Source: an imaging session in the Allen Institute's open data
# Two motor cortex neurons take turns fetching water, though working together would pay best

In this session a mouse could bring a water spout to its mouth with either of two neurons in its motor cortex. The spout moved fastest when both were active, but the two rarely worked together. One supplied three quarters of their drive, but went quiet when the mouse licked, so reaching for the water too early took away the signal that was delivering it. The other belonged to a small group of cells that became active when the animal moved or licked a dry spout. Over half an hour, neither neuron grew more active.

Their neighbours held two further surprises. One answered every reward, and answered more strongly the longer it had been since the last. Four others switched on and off for minutes at a time, whether or not the mouse was succeeding. All of this comes from 13 hand-picked cells in one mouse on one day, so it shows what such cells can do, and says little about how common they are.

## The circuit and the task

The cells lay 125 µm deep in primary motor cortex, at the top of layer 2/3. Excitatory neurons in this layer combine input from sensory cortex, thalamus and one another, and pass it on to the deeper cells that command movement. In this six-month-old female they expressed the calcium indicator jGCaMP8s and were imaged 30 times a second. Activity is given here as percent fluorescence above a cell's quiet baseline, measured within an outline drawn around the cell. It is an indirect measure of firing and includes some light from the surrounding mesh of axons and dendrites.

After about five minutes of recorded rest, the head-fixed mouse performed 171 complete trials in 34 minutes. A tone opened each trial. The spout then had ten seconds to travel 6 mm in 11 steps, after which a lick released water. Left alone, the spout crept through only about five steps. Activity above a threshold in either of two chosen neurons, called A and B here, sped it up. The mouse earned 65 rewards, on 38% of trials, and the spout took a median of 8.2 s to arrive on those trials.

In the usual version of this task a single neuron controls the spout. Mice then raise that neuron's activity within tens of trials, while most of its neighbours change little (Daie and colleagues, 2026 preprint, PMC12991118). How much earlier training this mouse had is not known from the session.

## The two drivers take turns

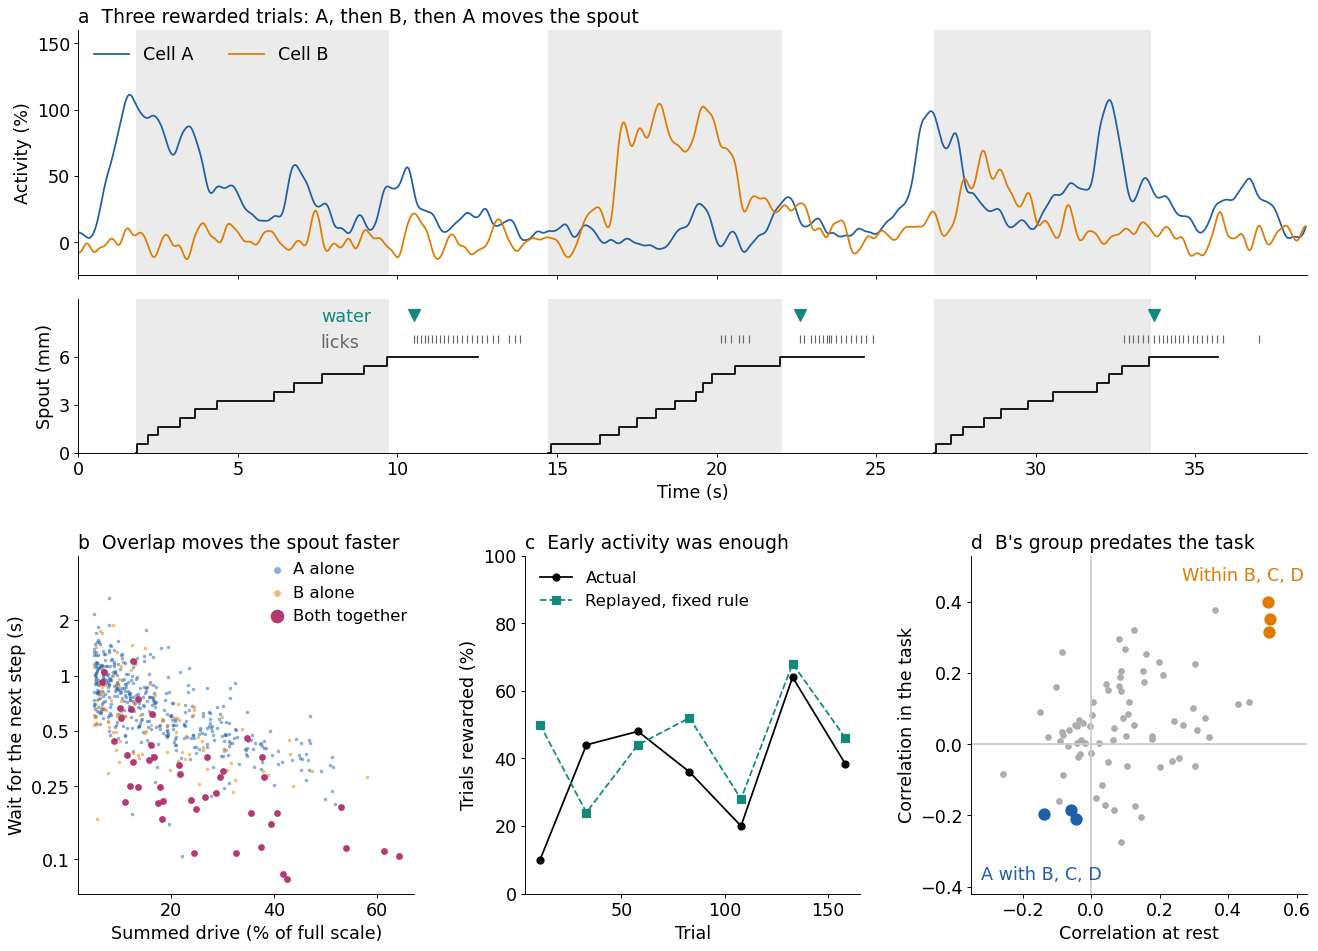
Either cell could win a trial (panel a, where grey marks the time from tone to arrival). A supplied 76% of the drive, meaning activity above threshold scaled as the apparatus scaled it. A was the larger contributor to 53 of the 65 rewards, and B to the other 12.

Together the cells were worth more than their sum. On the 45 steps to which both clearly contributed, the spout waited a median of 0.25 s, against 0.52 s when the same total drive came from one cell (panel b). The exact rule was not recorded, but the spout behaved roughly as though the two cells' effects were multiplied.

A simple model of the spout built on that rule predicted the outcome of 85% of held-out trials. With both cells it produced 70 rewards, close to the real 65. With A alone it produced 29, and with B alone 6. Many rewards therefore needed a share from each.

Those shares mostly came at different moments. Leaving out the first two minutes or so, A was above threshold for 29% of trial time and B for 4%, judged over quarter-second stretches. They were above it together only 28% as often as independent cells would be. Their second-to-second correlation was −0.20, where chance spanned ±0.06. It was nearly identical in each third of the session. It also held away from licking (−0.21) and when the brain was still (−0.17), so the tissue sliding under the microscope is an unlikely cause.

A plausible explanation is that A and B take part in different actions or postures that the mouse cannot adopt at once. Local inhibitory neurons could sharpen that division, but a negative correlation does not show that one cell suppresses the other.

## Success rose, but the cells did not improve

The mouse won 10% of its first 20 trials and 42% of the rest, which looks like rapid learning. But replayed against one fixed set of thresholds, with fading of the fluorescence allowed for, the cells' activity wins 50% of the first 20 trials and 44% of the rest (panel c). The early activity was already good enough for the later rule. The thresholds were eased during the first 30 trials, which explains part of the gain. The early spout also moved more slowly than those thresholds predict, for reasons the session does not reveal.

Neither cell's activity during trials showed a trend across the session; the rank correlations with trial number were 0.03 for A and 0.04 for B. Their overlap did not grow either. A averaged 27% in the first 20 trials and 23% afterwards. It was about as active during the earlier rest, when it earned nothing.

A did follow the rhythm of the task. On trials that followed a miss, so that no drinking intruded, it climbed from 16% before the tone to 28% between two and five seconds after it. That rise did not grow reliably over the session, and it bought little. Replayed trials succeeded 44% of the time when they started at the real tones and 39% of the time when they started at random moments.

The mouse thus lived mostly on activity that the cells already had. One guess at why is that the rule taught poorly. The best-paid pattern, both cells at once, filled less than 1% of trial time and so could seldom be reinforced. Meanwhile the spout advanced for A, advanced for B in a different state, and crept forward even when both were quiet. One session without a single-neuron comparison cannot test that idea.

## B belongs to a group that existed at rest

B had two close partners, C and D, which had no control over the spout. During rest, the correlations among the three were 0.50 to 0.53, the highest of all 78 pairs, owing largely to three shared episodes of activity. During the task they were 0.31 to 0.39 (panel d). A stood outside this group and was negatively correlated with all three in the task, at about −0.2.

The group seems to be tied to movement. The body was not tracked here, but small jolts of the brain give a rough sign that the animal has moved. After 40 jolts far from any recorded lick, B rose by 17 percentage points, C by 29 and D by 8, while A fell by 8. The three cells remained correlated, at 0.24 to 0.32, when the brain was still.

More broadly, pairs that were coupled at rest tended to be coupled in the task. With changes slower than about a minute set aside, the two patterns correlated at 0.44, well beyond what shuffled cell identities gave. The opposition between A and B is a possible exception. At rest their correlation was only −0.06, indistinguishable from zero, although five minutes is too short to show that it really differed from the task value.

Shared input related to body movement would account for the group, perhaps reinforced by connections among its members. On that reading, giving B control of the spout gave control to an existing pattern of activity, of which B was one visible part.

## A goes quiet during licking

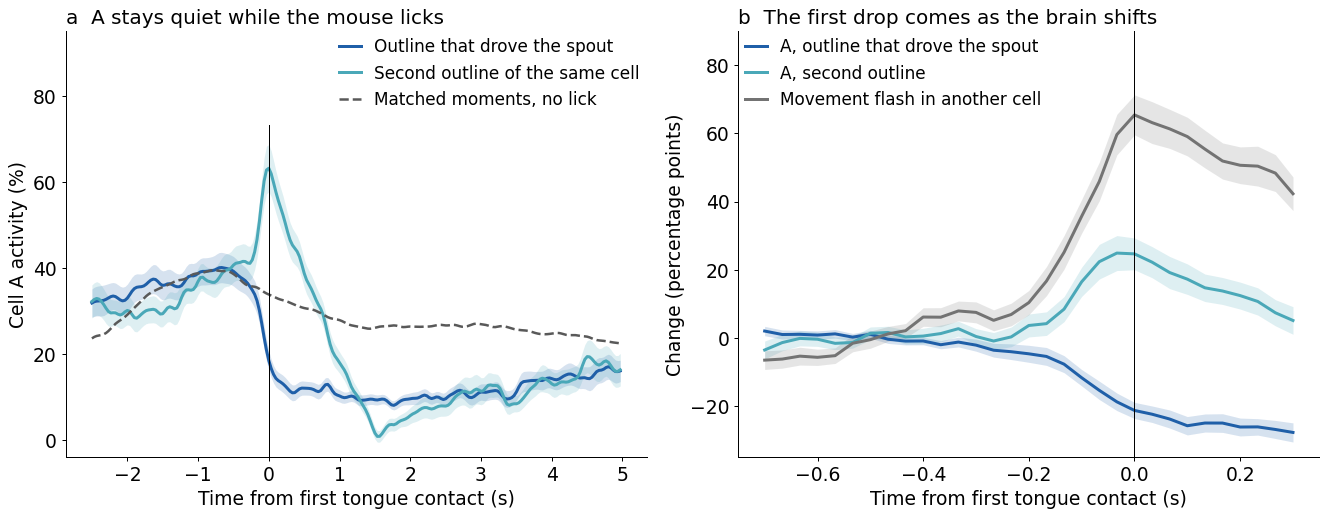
A's signal fell at the start of 81 of 85 licking bouts, on average from 40% to 13% (panel a; shaded bands are standard errors). It was more than a burst running its natural course: after equally active moments with no licking, A stayed at about 30%. Nor did it need water, since A also fell when the spout was dry.

The abrupt start of the fall, just before the tongue touched the spout, is probably in large part optical. Licking displaced the brain by about 3 µm, and the microscope caught up only about once a second. Another cell seemed to fire a sharp burst just before the first lick, but most of that signal vanished within a single frame when the microscope realigned. A's drop came at the same instant as that false burst, and was about five times faster than the decay of A's ordinary bursts. A second, overlapping outline of A even brightened at that moment, from 41% to 62% (panel b).

The quiet that followed does appear to belong to the cell. One to two and a half seconds into a bout the two outlines agreed, at 10% and 7%, against 26% without licking, and both stayed low once the brain had settled. A burst during that stretch in only 6% of bouts, against 40% of the matched moments. A is therefore quiet within about a second of the first lick, but whether it stops before the tongue moves is unknown.

The tongue could reach the spout a step or two before water became available, and in 34 trials the mouse started licking early. The two cells' combined drive then dropped by 79%, optical loss included, against 23% after similar moments without licking. B's share rose from 27% to 54%, but only because A had withdrawn. The cost to the mouse is uncertain, since 25 of these trials were still rewarded. Their last step took a median of 1.10 s, against 0.57 s on other rewarded trials, but about two thirds of that gap is expected simply because a slow step leaves more time to lick early.

A probably takes part in whatever the mouse does while waiting, and loses its input or is inhibited when licking takes over. In the mouth region of mouse premotor cortex, fast-spiking inhibitory neurons fire earlier and for longer than excitatory neurons during licking (PMC10255067). Inhibition of that kind could hold A down, but no inhibitory cells were recorded here.

## Water and dry licks engage different cells

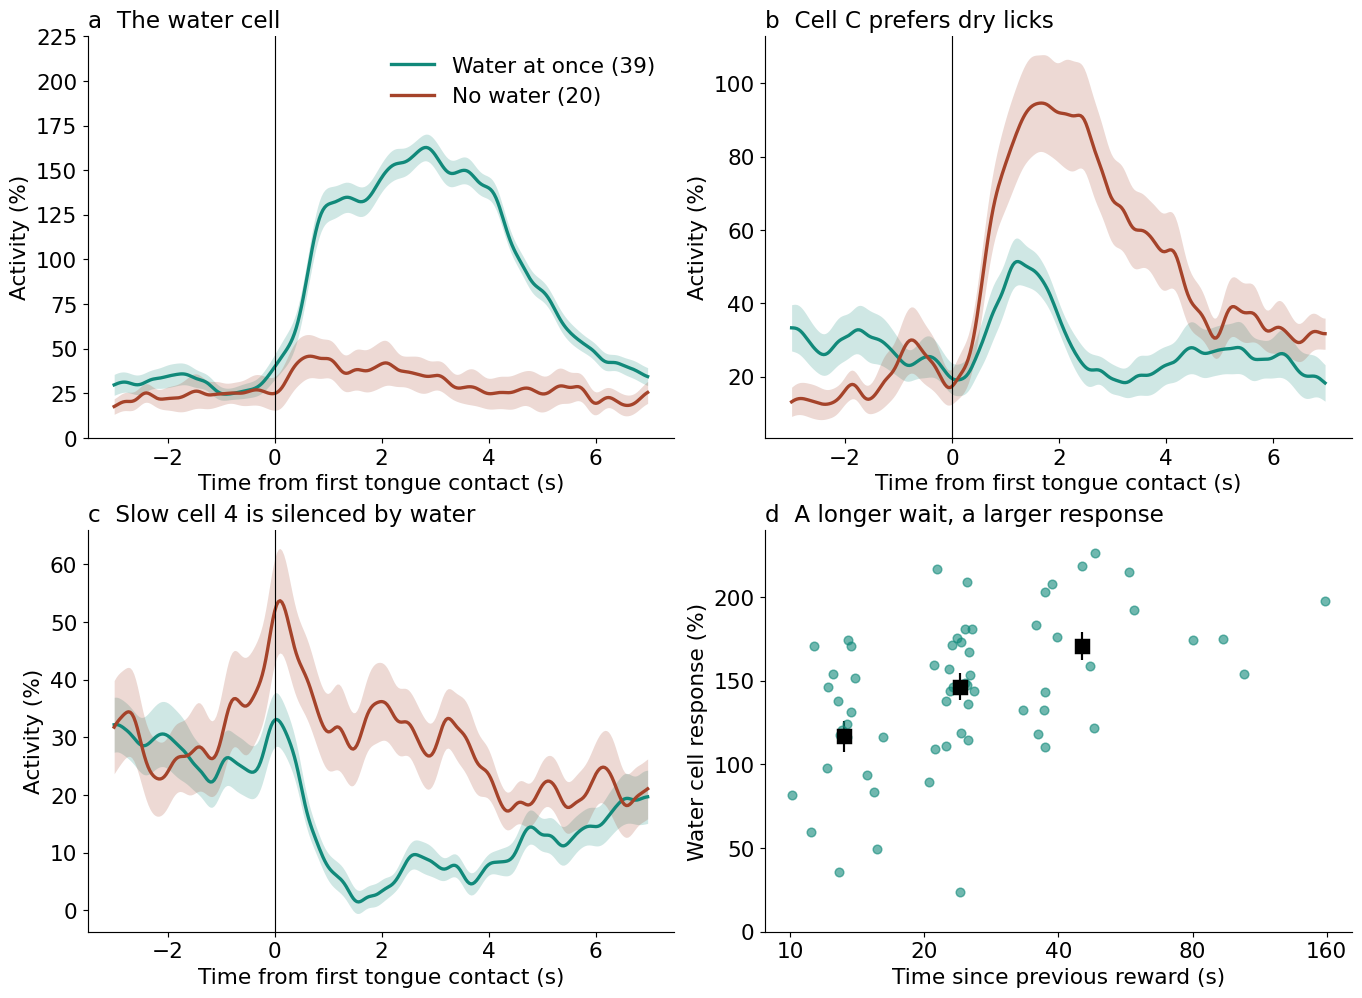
One neuron, the water cell, rose after all 65 rewards, from an average of 24% to 145%. Its response was slow. It peaked 2.9 s after delivery, about when licking ended, and stayed above half its height until 4.6 s.

Licking alone did not explain this. The cell reached 150% in bouts that brought water at once and only 36% in 20 bouts that brought none (panel a). Dry bouts were shorter, with a median of 6 licks against 21, so a better test comes from 22 bouts in which the mouse licked early and water came a median of 1.3 s late. The peak then moved from 2.8 to 4.1 s after the first lick, keeping time with the water. The cell is not a pure water detector, however, because it also had large bursts during rest and between rewards.

C did the opposite. One to two and a half seconds into a bout it reached 91% if the spout was dry and 42% if water came at once (panel b). B leaned the same way, at 33% against 14%. C also reached 94% in bouts where water merely came late. It therefore follows licking that is not promptly paid, whatever the trial's final outcome.

Water quietened much of the rest of the sample, with eight of the 13 cells falling after reward. A and B were bound to fall somewhat, since their activity had earned the reward, and in several other cells the fall shrank once moments of brain movement were set aside. Two neighbours, slow cells 3 and 4 below, gave clear cases even with the brain still, dropping from 45% to 14% and from 26% to 8%. Dry licking did not silence either one (panel c shows the second, whose bump at first contact may include movement).

Neurons that signal a missing reward are known in monkey motor cortex (PMC5001708), and C could be one. A plainer explanation fits equally well. Drinking involves swallowing and perhaps a settled posture, while straining for a distant spout recruits other muscles. The brain did move more in dry bouts, by 2.7 µm against 1.8 µm, and C also responded to movement outside licking. These cells distinguish outcomes, but they may do so by following what the body does about them.

## The water cell carries a trace of the last reward

The water cell's response depended on how long the mouse had gone without (panel d; black squares are group means). It averaged 117% when the previous reward lay less than 18 s back, 147% after 18 to 30 s, and 171% after longer gaps. The rank correlation across 64 intervals was 0.51, and the relation appeared in each half of the session. None of the other 12 cells showed such an increase.

Leftover calcium does not explain it, since activity before the reward was 23 to 25% in all three groups. The mouse also licked about equally, 16 to 18 times on average. Allowing for licking, prior activity and time in the session left a correlation of 0.46.

Change across the half hour was smaller. A little past halfway, the water valve's opening time was lengthened by a third, yet the response did not grow: it averaged 156% before and 134% after, a borderline decline. Growing satiety could have masked an effect of the larger drop.

Something in this cell or its inputs therefore recovers over tens of seconds. It could be adaptation of the cell's own excitability, depression of the synapses that report drinking, or a signal of how unexpected the reward was. The session cannot separate these, because a short gap also meant that the previous trial had succeeded.

## Four neighbours switch on and off for minutes

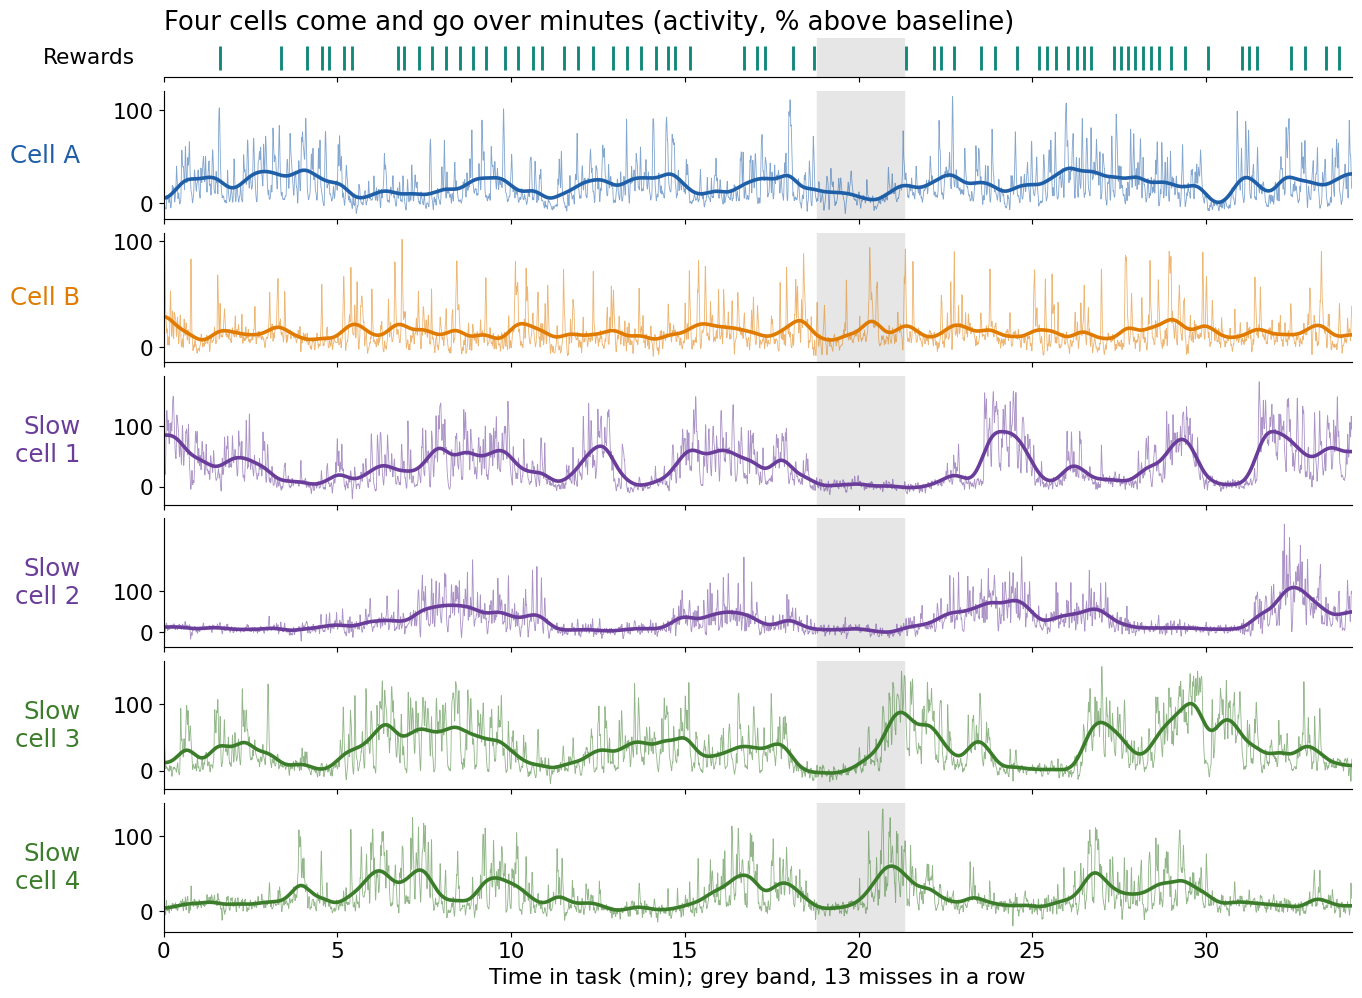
The trials repeated about every 12 s, but four cells stood out for keeping a much slower schedule (thin lines show activity, thick lines its slow average). Each passed through active spells with a median length of about 90 s and a maximum of about four minutes, separated by quiet spells of up to seven minutes. Their slow averages ranged from 4–7% when quiet to 44–68% when active. A cell's activity in the first five seconds of one trial predicted its activity in the next, with correlations of 0.48 to 0.73. For A and B the figures were 0.13 and 0.05, although A also waxed and waned over a smaller range.

The switches could be abrupt. Slow cell 1 was nearly silent throughout rest and active as the task began. Twice late in the session it went from silence to vigorous bursting within about two seconds, then kept bursting for more than a minute.

A single rise and fall in arousal would be expected to link all four. Instead they formed two pairs. Slow cells 1 and 2 correlated at 0.55, and slow cells 3 and 4, the two that water silenced most clearly, at 0.53. Two further cells with much weaker signals followed slow cell 3 about as closely (0.51 and 0.61), so the second pair may be part of a larger group. Correlations between the pairs lay between −0.14 and zero, though half an hour holds too few spells to exclude a moderate link. None of the four tracked the success rate. Slow drift of the brain's position accounted for 9 to 22% of their slow variation, and exceeded chance only for slow cell 4.

There was one striking shared silence. About 19 minutes in, the mouse missed 13 trials in a row. During the first seven, all four slow cells lay at 7% or less, against 21 to 42% on other missed trials. The field had not simply gone dark, because C was more active than usual, at 46% against 18%. The brain sat about 3 µm from its earlier position, as it might if the animal had changed posture. The second pair then came back before the rewards did, while the first pair stayed quiet.

In mouse prefrontal cortex, firing changes on these time scales largely follow arousal, and a cell that follows its neighbours over fractions of a second need not follow them over minutes (Okun and colleagues, 2019, PMC6458908). The two pairs here suggest at least two slow influences. In motor cortex, a reasonable guess is that they reflect postures or small repeated movements that the mouse adopts for a while and then abandons.

## What this suggests about the circuit

The neurons wired to the spout kept their other roles. A went quiet during licking, and B followed a movement-related group that was present before the first trial. Around them, cells distinguished drinking from dry licking over seconds and changed their participation over minutes. How well a motor cortex neuron can serve as a controller may depend as much on these existing ties as on its capacity to change. Here the apparatus paid best for joint activity in two cells that tended to alternate, and half an hour of practice left them no more active, and no more often active together, than they began.

